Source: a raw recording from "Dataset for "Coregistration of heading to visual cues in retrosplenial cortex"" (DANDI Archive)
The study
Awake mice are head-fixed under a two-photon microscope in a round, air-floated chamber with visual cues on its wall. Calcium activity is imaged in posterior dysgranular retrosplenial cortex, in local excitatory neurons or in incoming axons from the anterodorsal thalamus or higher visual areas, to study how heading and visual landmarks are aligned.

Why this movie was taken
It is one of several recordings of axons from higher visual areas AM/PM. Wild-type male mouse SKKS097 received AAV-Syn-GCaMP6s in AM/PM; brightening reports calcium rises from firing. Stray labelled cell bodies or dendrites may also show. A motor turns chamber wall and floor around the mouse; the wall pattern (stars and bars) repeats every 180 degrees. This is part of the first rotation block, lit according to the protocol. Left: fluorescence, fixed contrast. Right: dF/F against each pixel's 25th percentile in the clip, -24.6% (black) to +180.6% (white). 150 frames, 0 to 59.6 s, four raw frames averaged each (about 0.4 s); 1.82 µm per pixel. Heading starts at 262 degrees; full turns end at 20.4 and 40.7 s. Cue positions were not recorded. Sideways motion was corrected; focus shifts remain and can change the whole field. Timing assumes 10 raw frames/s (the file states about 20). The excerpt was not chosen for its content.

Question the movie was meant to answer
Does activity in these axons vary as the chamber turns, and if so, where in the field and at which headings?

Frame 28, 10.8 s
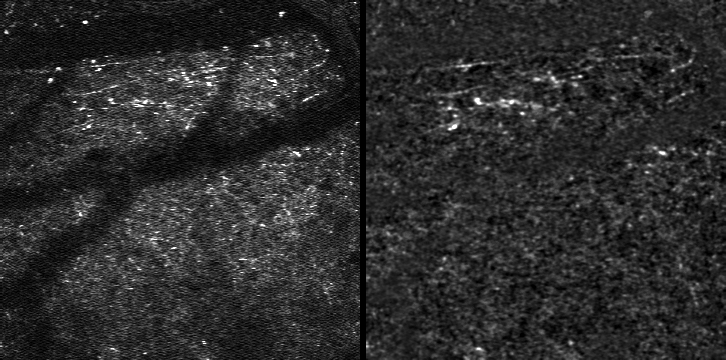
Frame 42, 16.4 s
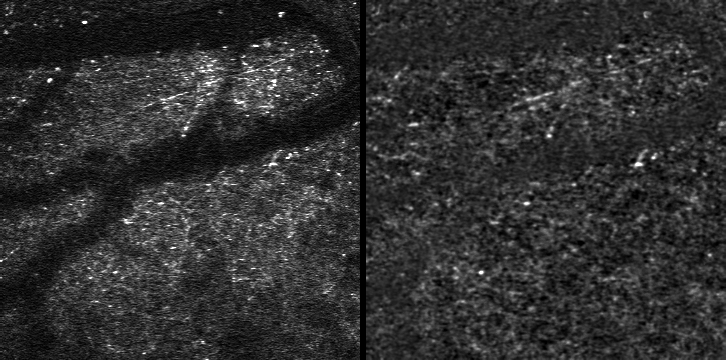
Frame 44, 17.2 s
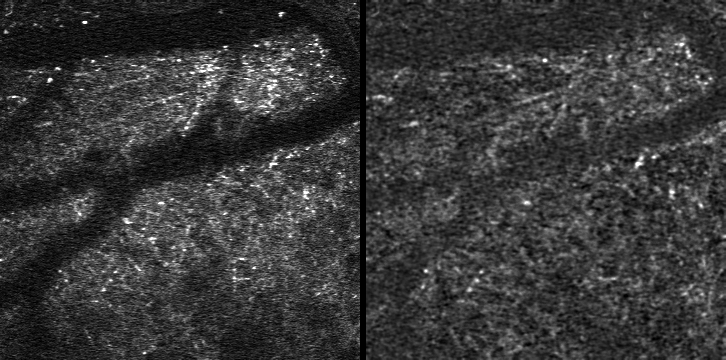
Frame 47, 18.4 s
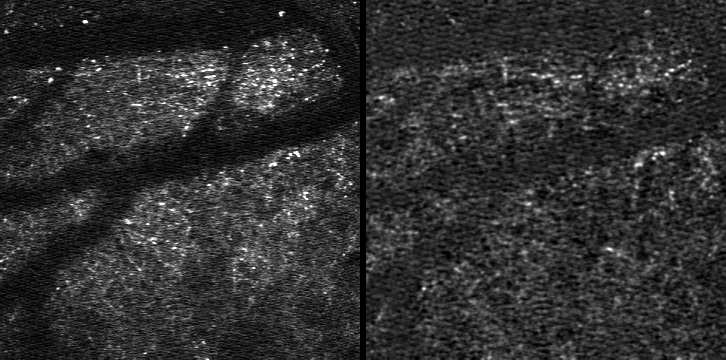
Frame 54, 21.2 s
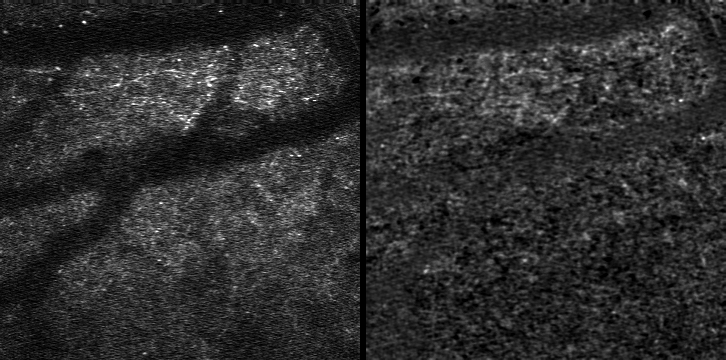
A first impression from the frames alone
The early bouton row and the later beaded axon may be one axon active once per turn. Seen: a row raised from about 8 to 13 s lies on nearly the same course as the beaded axon of 32 to 34.8 s and 52.0 to 52.4 s. All three episodes fall around the middle of a turn, and no such row stands out at 41 to 45 s, half a turn away. The notes treated the early row as separate. Inference: if they are one axon, it prefers one broad heading range rather than both matching phases. Onset, width and beading differ, so two neighbouring axons remain possible.

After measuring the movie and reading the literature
Two neighbouring fibres, one active every turn
Two bright rows taken for one nerve fibre prove to be different structures; one of them, a thin fibre, lit up near the same heading in 3 of 3 chamber turns and not half a turn away, but three turns are too few to show that it truly prefers that heading.

The needed tests that could not be run come first: lights-off turns, more than three turns, cue positions, running speed and a depth stack were not available. One that could be run, a shuffle over the whole field, came out weak for heading tuning.

The reader proposed that an early bouton row and a later beaded axon are one axon active once per turn. The identity is wrong. After registration the early row and the thin axon lie 5-9 pixels (9-16 um) apart on the left, meet in the middle, cross, and part again. The early row brightens from about 7.2 s while the thin axon is dark; the thin axon switches on beside it at 10.8 s. Its beads then match the third turn at zero shift (r=0.77), and those of the early row do not (r=-0.32). The early row does not return in turns 2 or 3.

The once-per-turn pattern belongs to the thin axon alone, and includes a first-turn episode that the early row hides. It is active in 3 of 3 turns, with onsets at headings 101, 116 and 104 degrees, and stays at baseline half a turn away in 3 of 3. The opposite response is at most about 13% of the preferred one. A search without hand masks picked out three pieces of it, all once-per-turn.

Whether this is heading preference is not shown. When each turn is rotated at random, the same rule is met in 21% of shuffles; over the field 18 of 250 regions pass, against 10.3 expected. A stricter correlation test gives p=0.01, but for one axon chosen by eye among many. A second rise at 161 degrees in turn 3 makes the preferred range broad. Twice-per-turn regions exceed chance more clearly, 30 against 10.0, in line with the paper.

Could processing have made it? The crossing paths and matching beads are in the fluorescence panel, not only in the dF/F display; saturation on the axon is 0.03%, and no frames are duplicated. Averaging to 0.4 s limits onset timing to about 7 degrees. The second onset falls in a focus disturbance and may be late. The unselected one-minute excerpt is the main limit: it holds fewer than three full turns.

The cause is untested: luck, a wall seam or scent, a spatially gated visual response, or a fibre from elsewhere. The paper reports visual axons as bimodal and may plot this one in a heat map. Unequal responses to identical views are known for AM and PM cell bodies. What is left as new is one candidate exception.

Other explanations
Identity: one axon for all episodes, about 3%; paths cross and lie up to 9 px apart, late axon dark while the early row is bright, early row absent in turns 2 and 3. Cause of the once-per-turn activity (shares): (1) luck or spontaneous/running-linked events in three turns, about 35%; for: 21% shuffle pass rate, 18 against 10.3 regions, axon picked by eye; against: onsets within 15 deg, correlation p=0.01. (2) An unintended single cue (wall seam, scent, floor mark, room view), about 30%; for: sharp onset at fixed heading; not testable, cue positions not recorded. (3) Response to the repeated pattern gated by a spatial or heading signal, about 15%; for: known in AM/PM cell bodies; no direct test. (4) Axon not from AM/PM or a stray local process, about 15%; no anatomy for this fibre. (5) Focus or motion, about 5%; against: shifts at most 0.5 px, focus steady at onsets 1 and 3, similar local focus at both headings; for: onset 2 falls while focus recovers (0.58 to 0.66), so its 116 deg may be late.

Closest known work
Nearest opened: PMC7861612 (Diamanti 2021, passages): cell bodies in AM, PM and four other higher areas respond unequally at two visually identical places in a virtual corridor; here it would be axons in retrosplenial cortex and heading during motor-driven rotation, but for one axon and three turns only. PMC10082791 (source, passages): same recordings, reports AM/PM axons as bimodal; what is left is one individual exception. PMC9761682 (passages): rat retrosplenial neurons mirror environment symmetry while canonical head-direction cells stay single-peaked; local neurons, not visual inputs. PMC7438634, PMC7064342, PMC8823706: search abstracts only, not opened; visual-cue and head-velocity signals in retrosplenial cortex.

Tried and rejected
Displaced copies of the axon mask (1,205 places, none as one-sided) were dropped as evidence: a displaced mask straddles several fibres, so the test is too easy to pass. The data-driven region test replaces it and is less favourable. Tracking the axon into rec_16005703 failed. The strict pixel repeat search misses this axon (lowest turn pair r 0.50, cut 0.6), so its 49 segments give no fraction of once-per-turn axons. Weak bins in the ridge trace (z below 3), or bins led by another structure, were not used. Not possible here: lights-off turns, more turns, running speed, cue positions, depth stack.

